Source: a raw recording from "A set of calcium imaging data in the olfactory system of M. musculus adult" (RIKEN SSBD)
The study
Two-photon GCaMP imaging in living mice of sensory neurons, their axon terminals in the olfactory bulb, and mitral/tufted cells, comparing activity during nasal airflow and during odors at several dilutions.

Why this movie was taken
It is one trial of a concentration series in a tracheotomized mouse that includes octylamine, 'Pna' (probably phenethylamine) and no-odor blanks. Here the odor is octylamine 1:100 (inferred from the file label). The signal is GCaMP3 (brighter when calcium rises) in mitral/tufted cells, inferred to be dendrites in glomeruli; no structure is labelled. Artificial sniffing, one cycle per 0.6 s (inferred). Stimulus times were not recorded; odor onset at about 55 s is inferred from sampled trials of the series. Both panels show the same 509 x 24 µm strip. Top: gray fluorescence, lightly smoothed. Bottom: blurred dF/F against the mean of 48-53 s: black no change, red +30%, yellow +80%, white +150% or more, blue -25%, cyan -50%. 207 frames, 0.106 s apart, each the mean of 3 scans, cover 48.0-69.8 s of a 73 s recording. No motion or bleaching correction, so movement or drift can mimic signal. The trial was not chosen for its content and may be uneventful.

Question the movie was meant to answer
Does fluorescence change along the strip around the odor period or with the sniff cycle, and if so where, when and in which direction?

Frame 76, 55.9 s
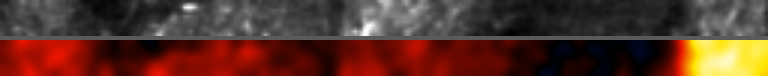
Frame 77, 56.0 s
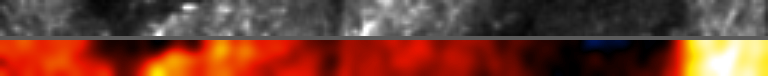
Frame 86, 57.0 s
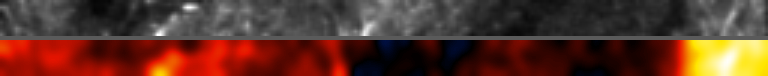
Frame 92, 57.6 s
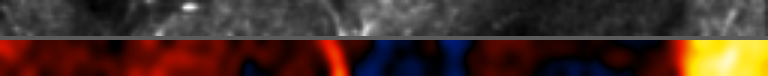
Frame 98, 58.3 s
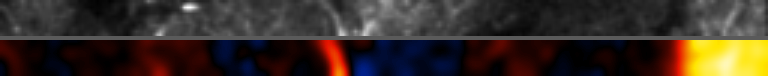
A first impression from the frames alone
A broad pair of brief rises brackets the sustained response of the end glomerulus. Seen: three territories rise together for a few sniffs from 55.9 s, return toward baseline, then rise again for about two sniffs at 61.4-62.1 s, just as the end glomerulus stops being renewed. Between these times the end glomerulus is continuously driven. The first rise starts one sniff after the end glomerulus, whereas the second begins on the last sniff that still raises it. Earlier notes say the patch and neuropil also rise near onset in a blank. Established: sensory neurons can respond to airflow. Inference: valve switching may change flow at both edges and excite airflow-sensitive channels, with octylamine adding to the first rise. A true odor-off response by release from inhibition is the alternative.

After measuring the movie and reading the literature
Brain patches react when a smell stops
In a single recording three patches of a mouse's smell centre brightened briefly at the start and again at the end of a strong odor while a fourth stayed on; the second brightening was missing in the single no-odor trial, so a change in air flow alone is an unlikely cause.

Seen: in one octylamine trial, 3 of 3 named areas rise at 55.9 s, fade over three to five sniffs, and rise again at 61.4-62.4 s, while the end glomerulus stays on and is last renewed at 61.44 s. The second rise is about 5 (left), 10 (neuropil) and 6 (patch) SD of 13 quiet jumps, and the dim tissue to the right does not move. Drift is a small fraction of a micrometre. Averaging or excerpting would not create it. Axial motion was not tested directly. Left peaks on the first offset sniff, neuropil on the second.

Untested: cause. No second octylamine trial, valve trace, varied duration or weaker octylamine could be examined.

The first reader's cause, a flow change at both edges, fits poorly. In the one blank the areas rise once near 55.3-55.9 s and fade as a plateau, then fall at 61.3 s (-0.06, -0.09, -0.21), with no tile rising. Flow or residual odor may still feed the first rise. Caution is due: the blank has small blips elsewhere, including dim right tissue near 61.4 s (0.088 against a largest quiet jump of 0.076), and its valve sequence is not recorded.

The off rise is therefore probably odor-dependent. How it arises is less clear, and the evidence differs by area. In neuropil, octylamine holds the signal below the blank level (-0.03 against 0.09), the off map matches octylamine onset (partial r 0.89) and not blank onset (0.11), and the largest off sniff comes when the end glomerulus is no longer renewed. That suits release from inhibition, the first reader's alternative. In the patch, the level is also below blank, but the map test is weak (0.35 against 0.12). In the left area neither test supports suppression (0.07 against 0.03; 0.50 against 0.45), and its peak on the last partial odor sniff suits a falling concentration.

With the other odor, the pair is absent in 3 of 3 trials. A different place, the end glomerulus, rises at odor end in 3 of 3; neuropil exceeds its quiet range in only 1 of 3. Off rises thus occur in this field, at places that depend on the odor.

The nearest paper opened, PMC4219419, reports occasional mitral off responses; PMC3578271 reports off responses in 2% of responding glomerular regions. What remains new is one unreplicated on-off pair in three areas. The likely source paper could not be read. I call it a new case of a known kind, of modest interest.

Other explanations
1. Flow or valve transient at both edges (first reader). For: the blank shows a real onset rise, also one full sniff late, so flow or residual odor may contribute to the first rise; the blank also has brief blips, end glomerulus +0.29 at 55.3 s (one sniff) and dim right tissue +0.26 in one frame near 61.4 s, two-sniff jump 0.088 against a largest quiet jump of 0.076. So something can happen at the off time without odor, but in another area. Against: 3 of 3 areas fall in the blank. About 15%, since n=1 blank and its valve sequence is not recorded.
2. Falling-concentration window: intermediate odor excites, strong odor suppresses (PMC11908152 reports such glomeruli). For: left rises most on the last, partly renewed odor sniff and is not suppressed below blank. Against, neuropil only: it peaks one sniff later without renewal of the end glomerulus and ignores the weak first sniff. About 30%, more likely for left. Needs weaker octylamine.
3. Flow drive masked by odor, then unmasked. For: neuropil and patch are below blank level; patch map does not exclude it. Against: the blank drive ends at about 61.3 s. Possible contributor.
4. Motion, focus, scatter or display. Against: sub-pixel drift, unmoved dim tissue, signal in the gray panel; end glomerulus is falling at the time. Under 5%; axial motion untested.
5. Chance event. 5-10 SD, coincident with odor end, but one trial: about 5%.

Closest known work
Nearest: PMC4219419 (opened at passages): two-photon imaging of mouse bulb; mitral cells occasionally show off responses (citing Davison and Katz 2007, Kato et al. 2012), none in almost 1000 external tufted cell-odor pairs. Same: off responses of output neurons. Differs: cell bodies, no airflow blank comparison in the passages read. Left as new: only a paired on-off rise in three areas beside a sustained glomerulus, in one trial.
PMC3578271 (opened at passages): juxtaglomerular off responses that follow stimulus duration; 2% of responding glomerular regions. Same: glomerular-layer off rises. Differs: other cell types, pure off responses.
PMC11908152 (opened at passages): non-monotonic concentration responses and suppression in mitral/tufted glomeruli. Differs: amplitudes during odor; no offset result in passages read.
PMC8059884 (opened at passages): diverse, transient and biphasic glutamate drive. Differs: glutamate sensor, no offset pair in passages read.
PMC13116878 (opened at passages): cites Iwata 2017 for airflow responses in about half of glomeruli on axons and 80% on mitral dendrites. Supports airflow drive only.
PMC7335155 (abstract only): antagonism at sensory neurons, a possible peripheral suppression.

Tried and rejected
Whole-strip dF/F map correlation (off-mid against blank onset -0.14) was replaced by within-area raw maps and then by maps with resting brightness removed; the last showed the map argument is strong only in neuropil. Registration for a jump at offset found none beyond sub-pixel drift. Quiet-jump statistics were redone with 12-13 windows per trial, lowering left from about 7 to 5 SD and raising neuropil to about 10. An initial statement that 'Pna' trials repeat a neuropil off rise was narrowed to 1 of 3. The output of a check was cut off after part of Pna900; a check gives all five trials.

